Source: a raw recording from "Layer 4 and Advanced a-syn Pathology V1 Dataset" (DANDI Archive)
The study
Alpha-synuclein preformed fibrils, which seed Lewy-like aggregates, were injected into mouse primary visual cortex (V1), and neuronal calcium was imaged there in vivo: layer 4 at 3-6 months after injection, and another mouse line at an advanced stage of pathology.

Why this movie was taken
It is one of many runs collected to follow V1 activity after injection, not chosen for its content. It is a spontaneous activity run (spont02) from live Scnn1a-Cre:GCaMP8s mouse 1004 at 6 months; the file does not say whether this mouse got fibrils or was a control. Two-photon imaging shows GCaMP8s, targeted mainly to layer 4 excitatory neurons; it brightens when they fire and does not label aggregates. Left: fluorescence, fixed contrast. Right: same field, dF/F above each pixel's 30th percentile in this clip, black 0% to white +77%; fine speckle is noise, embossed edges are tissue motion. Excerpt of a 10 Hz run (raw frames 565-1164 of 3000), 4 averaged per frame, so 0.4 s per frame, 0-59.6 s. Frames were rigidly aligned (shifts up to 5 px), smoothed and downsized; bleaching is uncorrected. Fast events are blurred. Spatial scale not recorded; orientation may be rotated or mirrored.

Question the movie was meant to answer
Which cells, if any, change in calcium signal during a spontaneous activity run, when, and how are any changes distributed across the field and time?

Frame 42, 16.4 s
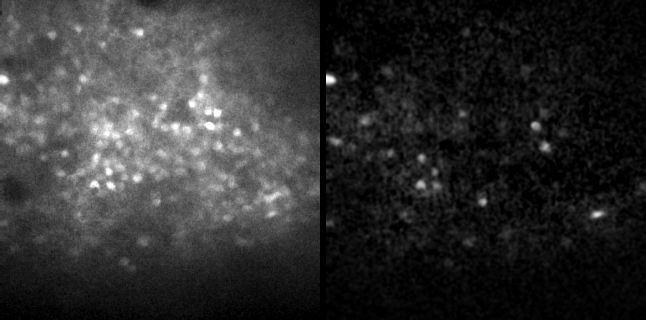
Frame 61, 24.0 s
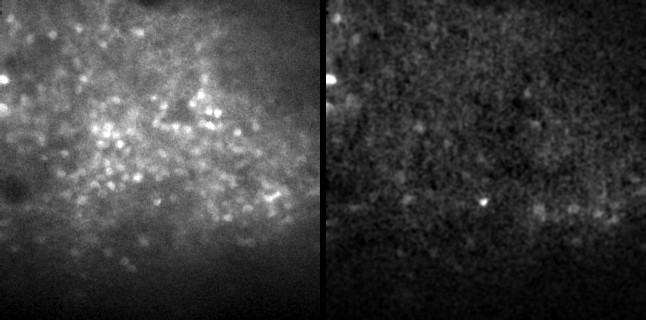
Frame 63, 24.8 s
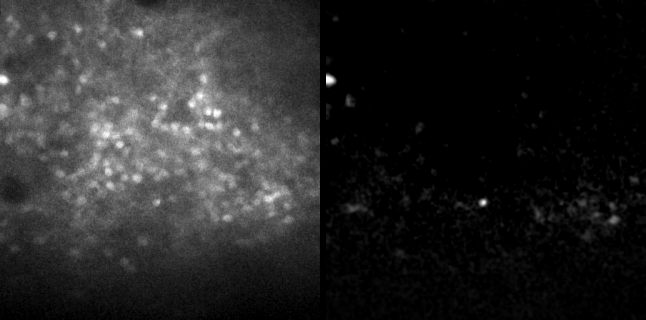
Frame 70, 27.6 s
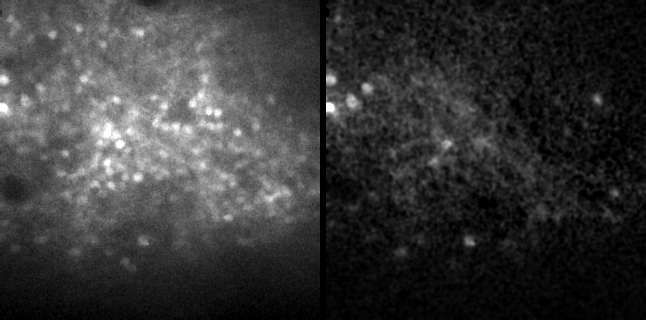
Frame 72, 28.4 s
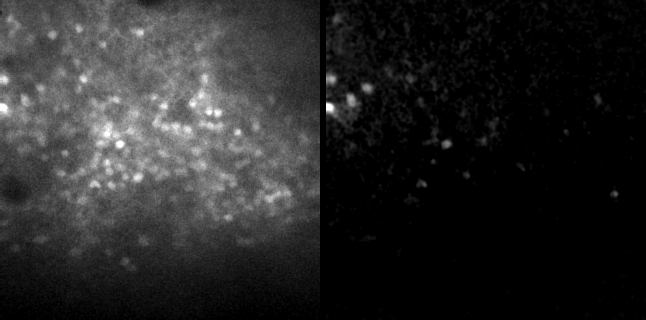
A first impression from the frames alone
Two widely separated neurons are co-recruited twice, with the far-side cell ahead each time. At 15.2 s the far-side soma is strong while the edge neuron is only emerging, and by 16.4 s both are bright. At 58.0 s what appears to be the same far-side soma lights up, and the same edge neuron joins by 58.4 s, although the general glow is falling. The notes describe both episodes but do not link them as a repeated pair. Known long-range horizontal connections, shared tuning or a common arousal input could link distant neurons. Two coincidences may be chance. The edge neuron also fires without this partner (22-25 s, 27.6 s), and the far-side cells are weakly active near 44-47 s without a clear edge response, so any link is conditional. The identity match is by position only.

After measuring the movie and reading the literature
Two distant neurons brighten together twice, probably by chance
Two nerve cells on opposite sides of a one-minute brain recording brightened within half a second of each other twice, but 34 of 1,121 cell pairs did so too, and the claimed fixed order is seen in only one of the two events.

The claim needs a consistent lead, and that test came out against it. At four fixed thresholds the two cells are tied in the first episode, both crossing in frame 39; only in the second does the far cell lead, by about one 0.4 s frame. So the lead is seen in 1 of 2 episodes. A half-rise measure puts the far cell ahead in both, by 0.20 and 0.43 s, but in the first this reflects the edge cell's longer climb. The deciding tests, lags and recurrence over all 3000 raw frames at 10 Hz, cannot be run here.

The co-recruitment is real. Two somata almost a full field apart rise by 0.4 to 0.8 dF/F above local glow in 2 of 2 episodes, with matching footprints. Yet the far cell shares only 2 of its 3 onsets and the edge cell 2 of its 4.

Such pairs are common. By one rule, 34 of 1121 active pairs meet at least twice, 8 of them among 253 pairs at least 200 px apart. Shifting cells independently predicts 13.9, so timing is shared across the field. Keeping the number of onsets in each frame predicts 24.5 pairs (14-36) and 4.5 distant pairs (1-9): the counts are high but within range. A consistent order occurs in 27 of 34 pairs, near the 72% expected.

Several results point the other way. This pair ranks first of 253 distant pairs by rate-of-rise correlation, with family-wise p about 0.03, weakening to 0.11 and 0.23 when three and five shared components are removed. Its own shift test gives 4.7%, uncorrected for having been picked after viewing. The same mouse's other clips, from a different field, contain excess repeated pairs even with frame counts kept, although not significantly among distant pairs. An ensemble link is therefore possible but not supported.

Could processing have made it? The footprints argue against motion, projection or cropping as the source of the signals, although the image match is low at frame 39 and the picture jumps at frame 147. Averaging four raw frames does hide true lags, the display clips the edge cell's first peak but not its onset, and a 60 s excerpt of a 300 s run leaves only two joint events.

What is seen is two joint brightenings. The cause is untested: arousal or movement is plausible because onset counts rise weakly with image jumps, but no behaviour or treatment is recorded. The nearest work opened, PMC8376248, already describes recurring spontaneous V1 ensembles; nothing established here is new. No source paper was found.

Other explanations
1. Shared ensemble, tuning or input beyond field-wide drive: about 15%. For: rank 1 of 253 distant pairs; same-mouse clips hold excess pairs. Against: 1 of 3 far onsets and 2 of 4 edge onsets are unshared; significance fades when 3 or 5 components are removed; in those clips the excess is not significant for distant pairs. Untested: tuning. 
2. Directed influence from far to edge cell: about 2%. For: far leads by about 0.4-0.5 s in episode 2. Against: tie in episode 1, no edge event after the third far event. Untestable at 0.4 s per frame. 
3. Motion, cropping or neuropil artefact: about 5%. For: registration jump of 0.65 px between frames 146 and 147; image match low at frame 39 (0.918; 5th percentile 0.916); onset count correlates with jumps (rho 0.31) and with poor image match (rho -0.30); edge soma is cut by the border. Against: soma-shaped, repeatable footprints, signals lasting after the match recovers, border tissue dimming as the edge cell brightens at frame 147. 
4. Fibril-related synchrony: about 3%, untestable, treatment unknown.

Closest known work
Nearest: PMC8376248 (opened in part). Same: recurring co-active groups of neurons in spontaneous activity of awake mouse V1, tested against shuffled activity. Differs: layer 2/3, many cells, sessions over weeks, no single-pair order claim. Left as new: nothing that the evidence establishes. 
PMC9512619 (opened in part): about 47% of excitatory visual cortex neurons, layer 4 included, are modulated around spontaneous fidgets. Same: a common drive able to co-recruit distant cells. Differs: behaviour was filmed. 
PMC8643497 (opened in part): fibril-seeded mice have higher S1 pair correlations during whisking, not when stationary. Differs: area, layer, known treatment. 
PMC5519560 (opened in part): V1 neuropil fluctuations are coherent to at least 200 um, more so than cells. Differs: layer 2/3, grating stimuli.

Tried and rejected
Different far cell at the second time: rejected. Border fill: rejected. Repeated frames: none (smallest frame difference 6.2). Field matching with flips and small rotations: main to the other mouse 1004 clips 0.17, like unrelated mice, while those two clips match at 0.98, a working positive control. Detector control: a copy of the far trace implanted one frame late in a silent ROI gave threshold crossings at frames 40-41, 109-110 and 147-148. Dropping episodes: best lag is one frame (0.39) without episode 1, and zero (0.40) without episode 2, so the lag is not constant. Changing thresholds and windows: excess over independent shifts persists in the main clip, though not over the count-preserving null. My first draft called the lead consistent by half-rise; fixed thresholds overturned that for episode 1. Not possible: full 3000 raw frames at 10 Hz, behaviour, tuning.

